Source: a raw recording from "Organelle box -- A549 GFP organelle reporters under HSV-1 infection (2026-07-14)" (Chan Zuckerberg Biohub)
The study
Live A549 human lung adenocarcinoma cells, each well carrying one of six GFP-tagged organelle markers, were left uninfected or infected with mCherry-tagged herpes simplex virus 1 at MOI 3 and imaged every 3 h on a spinning-disk confocal.

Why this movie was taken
It is one uninfected control field (well A5) from a collection for comparing organelles with and without infection; this marker has 18 control and 32 infected fields. Top left: GFP-tagged PNPLA2, a lipid droplet marker, as a maximum projection that may not span the whole cell depth. Top right: label-free phase, one plane. Bottom left: the virus's mCherry channel, one plane; no virus was added here. Bottom right: Hoechst (DNA), one plane. There are 7 frames, at 0, 3, 6, 9, 12, 15 and 18 h after virus was added to the infected wells; 0.351 µm per pixel. Cells can move, divide or detach unseen between frames. Fluorescence is reduced in size, with fixed contrast and gamma 0.7; the brightest parts can saturate. Bleaching, drift and focus are not corrected. Fields of one well may overlap and are not independent replicates.

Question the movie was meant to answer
Without virus, how do the PNPLA2 signal, the cells and their nuclei look over 18 h, and do they change?

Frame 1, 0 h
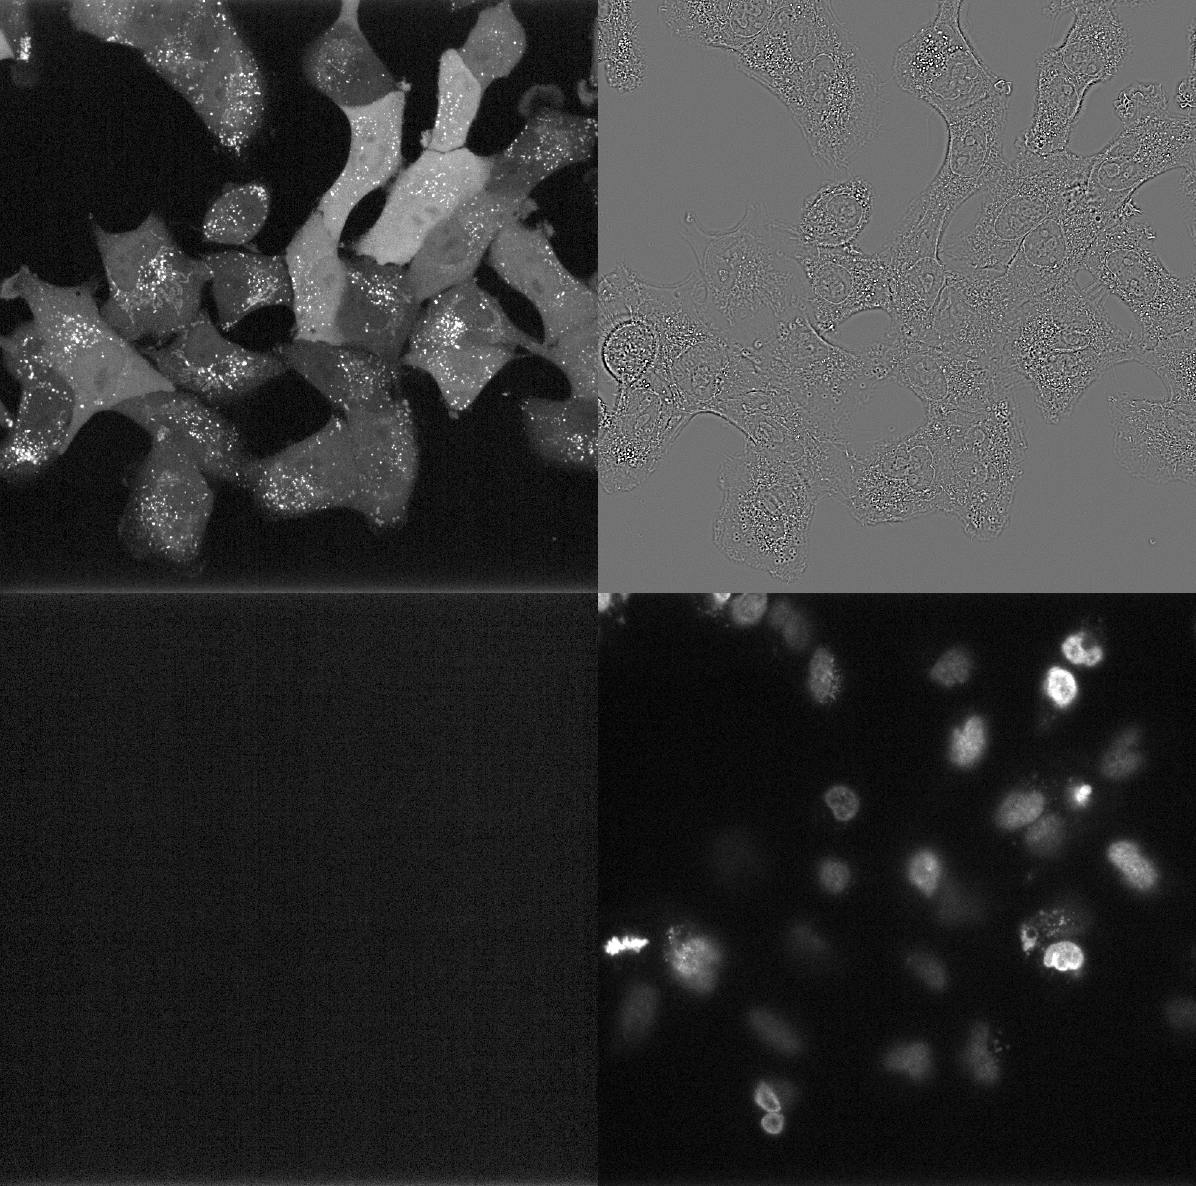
These A549 lung adenocarcinoma cells store surplus fatty acids as triglyceride in lipid droplets, which bud from the ER. PNPLA2 (ATGL) works on the droplet surface, cutting the first fatty acid from triglyceride. In other cells, its activity depends on the co-activator CGI-58 and is restrained by perilipins and G0S2, and the released fatty acids can fuel mitochondria or build membranes. The GFP tag shows where the lipase sits, not how active it is. The experiment asks how this arrangement behaves over 18 h without HSV-1, as a baseline for infected wells.

At the start, the lipase is divided between bright puncta, probably droplets, and a diffuse cytoplasmic pool. Many cells cluster puncta beside the nucleus, while several with a strong diffuse pool show finer, scattered ones, suggesting uneven expression or droplet load. A few cells also carry thread-like signal, possibly ER or mitochondria. The cells are spread in a loose, subconfluent sheet with open space to move into. One rounded cell at the sheet's edge holds its chromosomes in a compact bar, a metaphase plate, so the population is cycling. Most nuclei are oval, but a few are lobed, and one small, very bright Hoechst body may be a dying cell's condensed chromatin. The mCherry channel shows no viral signal.

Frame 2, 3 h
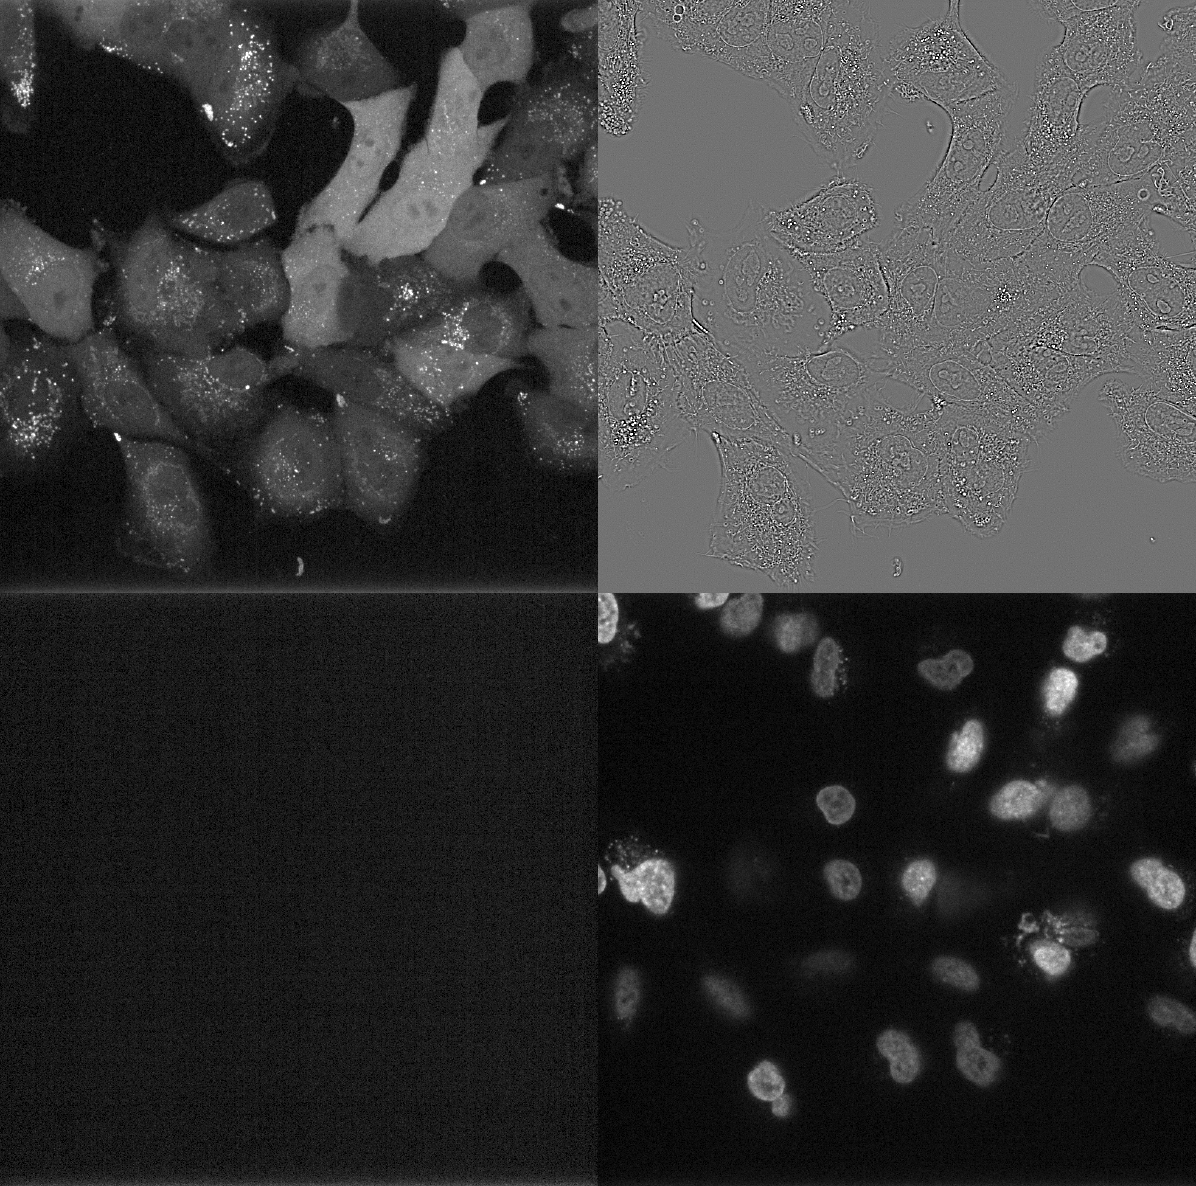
The lipase's punctate pool shrinks in many cells while its diffuse pool persists. Puncta become fewer and finer in both strongly and weakly expressing cells, most clearly along the sheet's lower edge, although some cells keep dense clusters. The retained diffuse signal argues against simple bleaching. The cells may be burning stored triglyceride, or lipase may be leaving the droplets. However, nuclei are sharper in Hoechst, so a focal shift could also have dropped some puncta from the projection. A faint perinuclear rim now shows in several cells, possibly ER.

The cells are crawling and spreading, probably through actin-driven protrusion: the small, isolated cell flattens against its neighbours, and cells at the sheet's left side rearrange substantially. The metaphase cell is no longer seen. It probably completed mitosis, but its daughters cannot be identified with confidence. The small, bright Hoechst body has also gone, so its fate is unresolved. Most nuclei remain smooth or lobed and intact, and mCherry stays at background.

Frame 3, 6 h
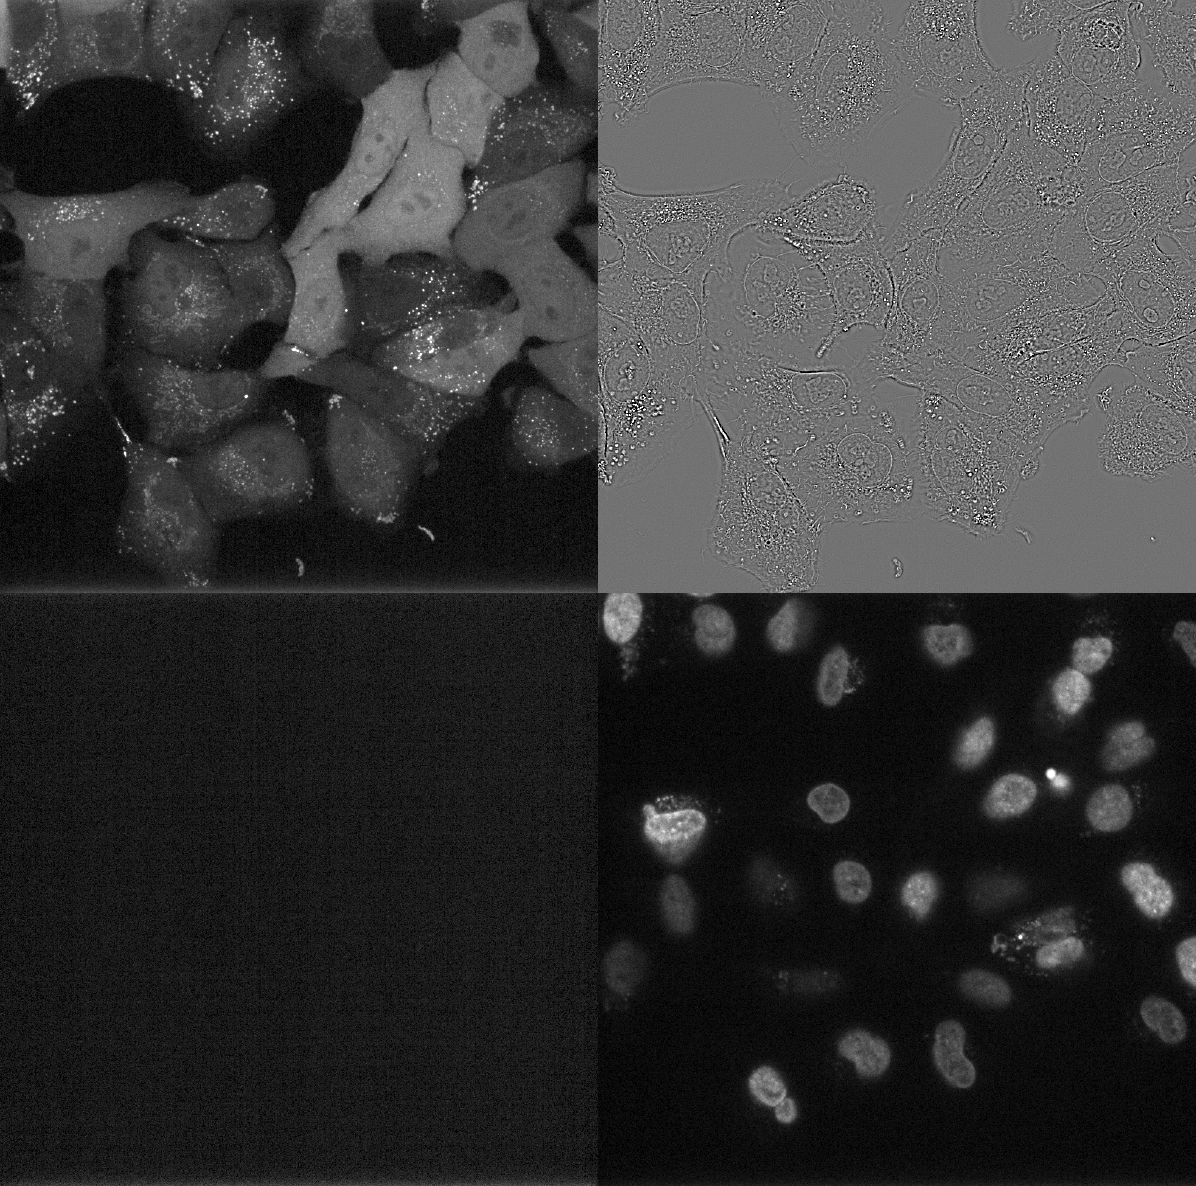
The lipase's droplet pool is not draining steadily. Some lower-edge cells still carry fine, sparse puncta, but dense clusters persist in the upper cell and the central pair, and one upper-right cell shows brighter puncta. This weakens the idea of uniform triglyceride depletion and favours cell-by-cell turnover of droplets or lipase binding, with focus still a possible contributor. In the strongest expressers, nucleoli stand out as dark spots within a diffuse nuclear haze, so some tagged lipase, or GFP cut from it, is probably in the nucleoplasm.

The cells keep migrating: the bright left-hand cell stretches along the gap to meet its neighbour, carrying its nucleus with it. Two compact, intensely Hoechst-positive bodies appear beside an intact nucleus, probably apoptotic fragments, though their source is not seen. Extranuclear Hoechst specks now appear in more cells, perhaps dye in lysosomes or mitochondrial DNA. No mitosis is visible, most nuclei stay intact, and mCherry remains at background.

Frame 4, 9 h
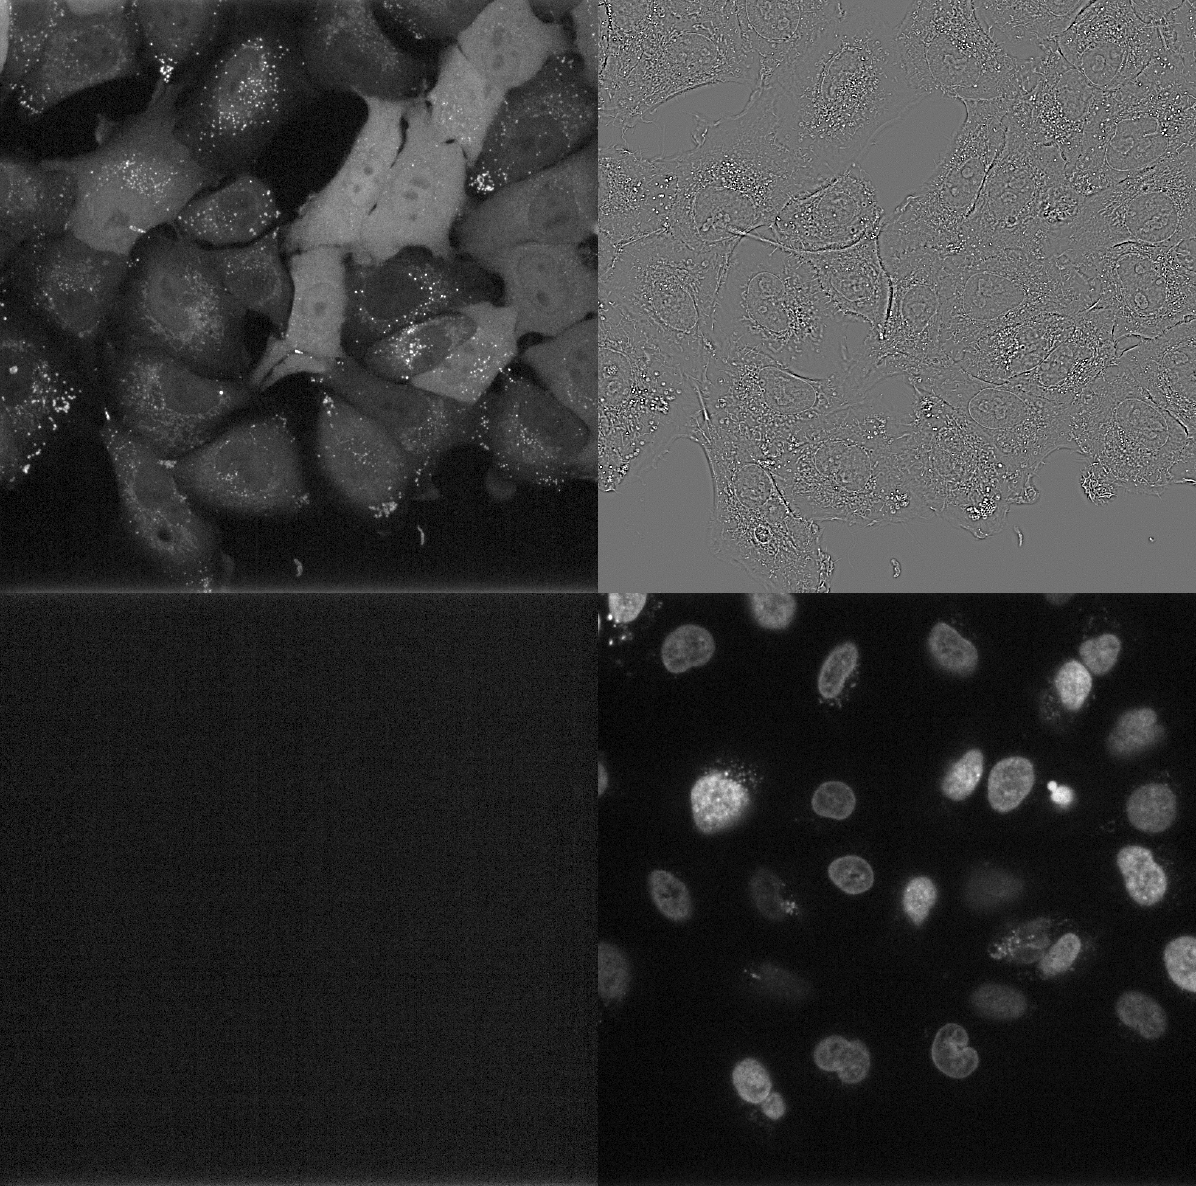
The lipase still keeps both its pools at 9 h, with no field-wide loss of puncta, so neither draining nor accumulation has taken over. Dense clusters persist in the upper cell and central pair, while the lower-edge cells keep finer puncta. In the bright left-hand cell, puncta stay in a cluster on the leading side of the nucleus, where they already lay at 6 h, so the droplets travel with the cell, probably held there by its microtubule network. Extranuclear Hoechst specks share this region but do not coincide with lipase puncta more than their crowding would predict. They therefore probably mark neighbouring structures such as lysosomes, and most puncta remain better explained as droplets.

That left-hand cell advances and narrows the gap to the upper cell. Its nucleus now looks rounder than the crescent seen in Hoechst at 6 h, but the phase outline was already full then, so a different optical section through a lobed nucleus explains this better than released compression. A bean-shaped lower-edge nucleus becomes deeply notched. Both stay intact, which argues against death. The condensed Hoechst bodies persist as a pair, so they have not been cleared. No mitosis is visible, and mCherry remains at background.

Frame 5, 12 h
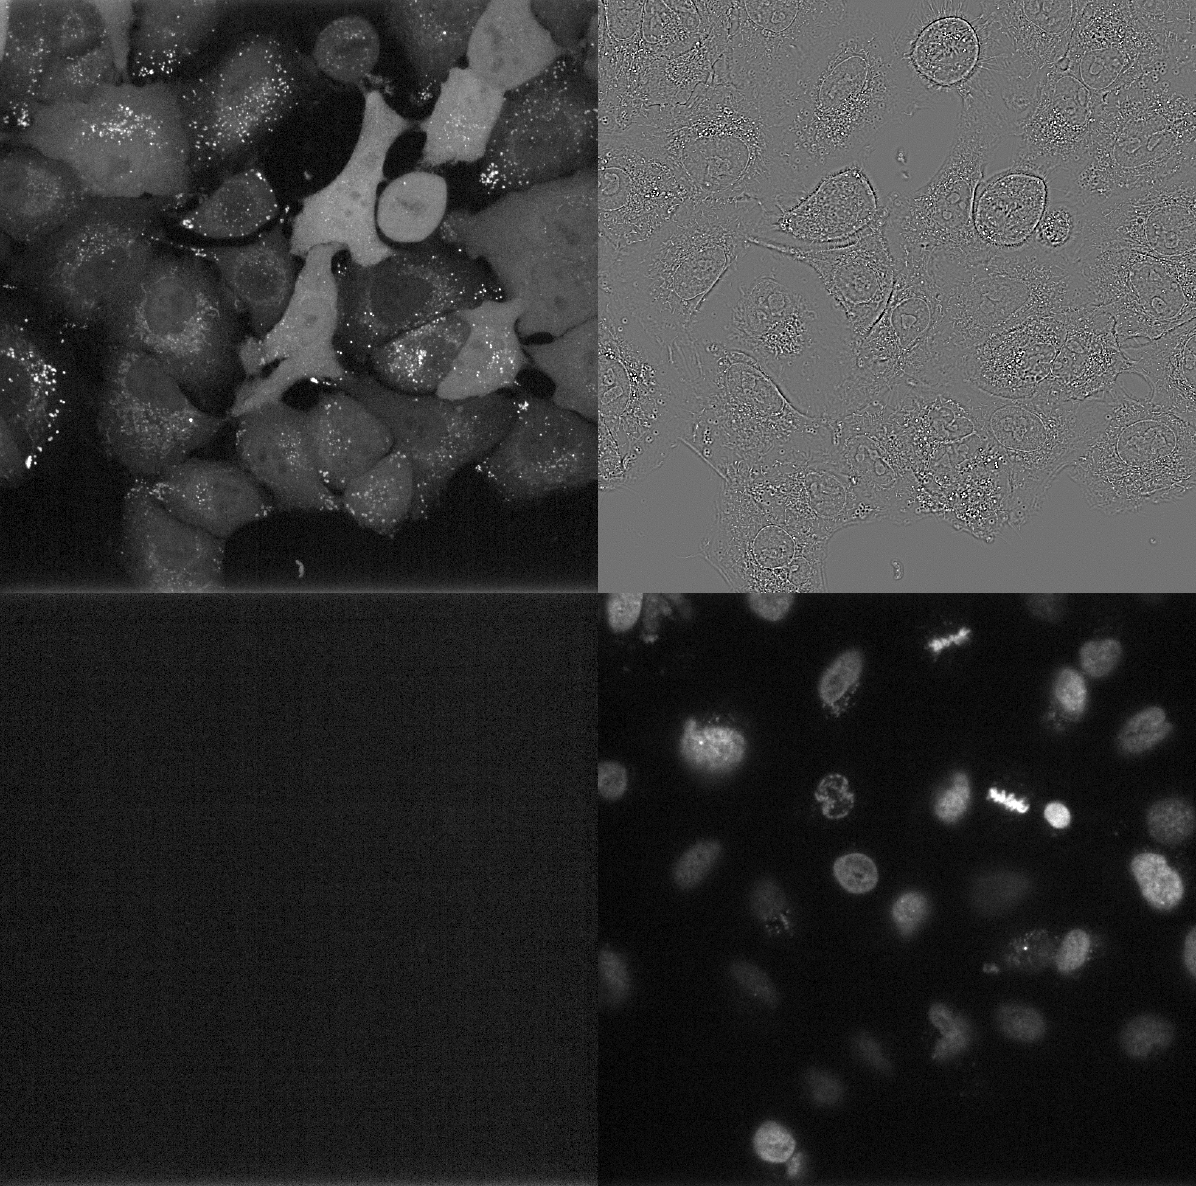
The sheet is actively dividing at 12 h. Two cells have rounded up with their chromosomes aligned in edge-on metaphase plates, one at the upper gap and one a strong expresser. The small central cell is probably in prophase: its chromatin has condensed into threads within a still nucleus-shaped outline. Along the lower edge, division has run to completion unseen since 9 h. One broad cell is replaced by two smaller ones, each with its own nucleus, and its neighbour with the deeply notched nucleus has probably divided as well. These smaller cells keep lipase puncta.

In the strong expresser, the lipase now fills the cell except for a darker band at the chromosome plate, and the dark nucleoli seen earlier are gone, as expected once nucleoli disassemble and the nuclear envelope opens. Its rounding leaves gaps beside its neighbour, which is drawn into a concave, stretched shape. The prophase cell keeps about as many puncta as at 9 h, similarly spread around its nucleus, so entering prophase does not visibly rearrange droplets. Elsewhere both lipase pools persist, including dense clusters in the central pair. The left-hand cell moves up into the gap, carrying its nucleus and puncta.

The condensed Hoechst pair now appears as one body within a small, granular remnant, supporting apoptosis. mCherry stays at background, so division and occasional death belong to the uninfected baseline.

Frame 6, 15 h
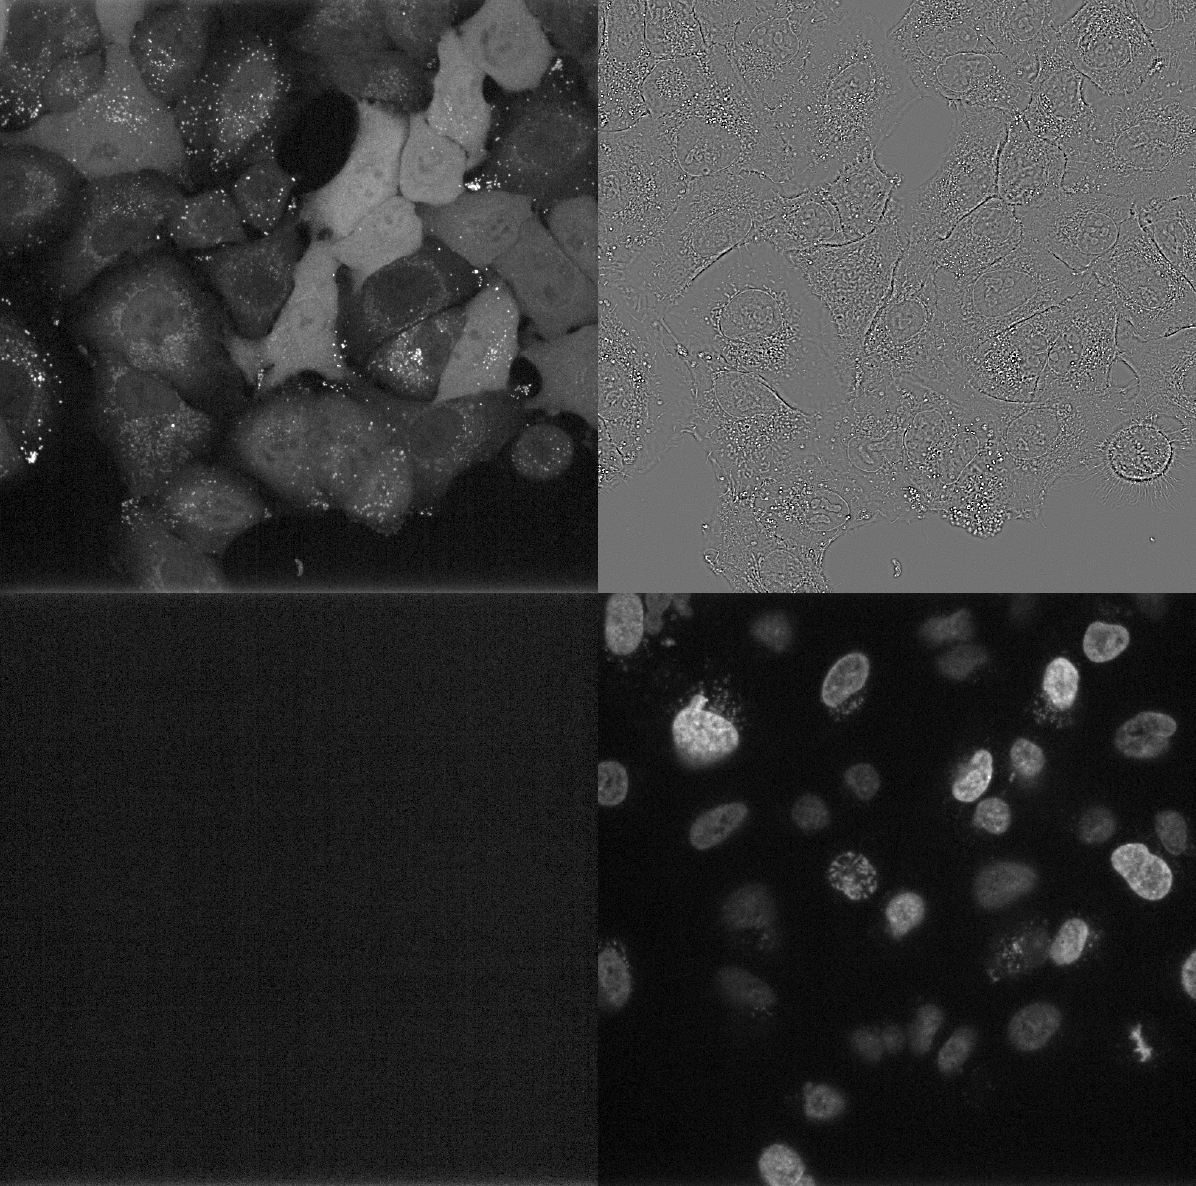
All three cells caught in mitosis at 12 h have probably divided. A pair of smaller cells with compact interphase nuclei now replaces each one, and the daughters have flattened back among their neighbours. The strong expresser's daughters have both inherited a bright diffuse lipase pool. Those of the former prophase cell both carry puncta, so droplets were probably partitioned passively with the cytoplasm. Near the right edge, a cell that had one large nucleus at 12 h also gives way to two smaller cells with small nuclei and similar lipase levels, probably another division completed within the interval.

Division continues. The cell below the former prophase cell's daughters has condensed its chromatin into separate threads, indicating prophase. At the lower-right edge, a spread cell has rounded on radiating retraction fibres, with its chromosomes in an irregular plate, at late prometaphase or metaphase. It keeps fine lipase puncta, so entering mitosis does not require droplets to disappear.

Along the lower edge, two separate smaller nuclei now lie where a V-shaped pair was seen at 12 h, supporting division there. The apoptotic remnant is gone, whether detached or engulfed. A small Hoechst body beside one of the strong expresser's daughters could be a fragment of it or a micronucleus. Elsewhere both lipase pools persist, and mCherry stays at background.

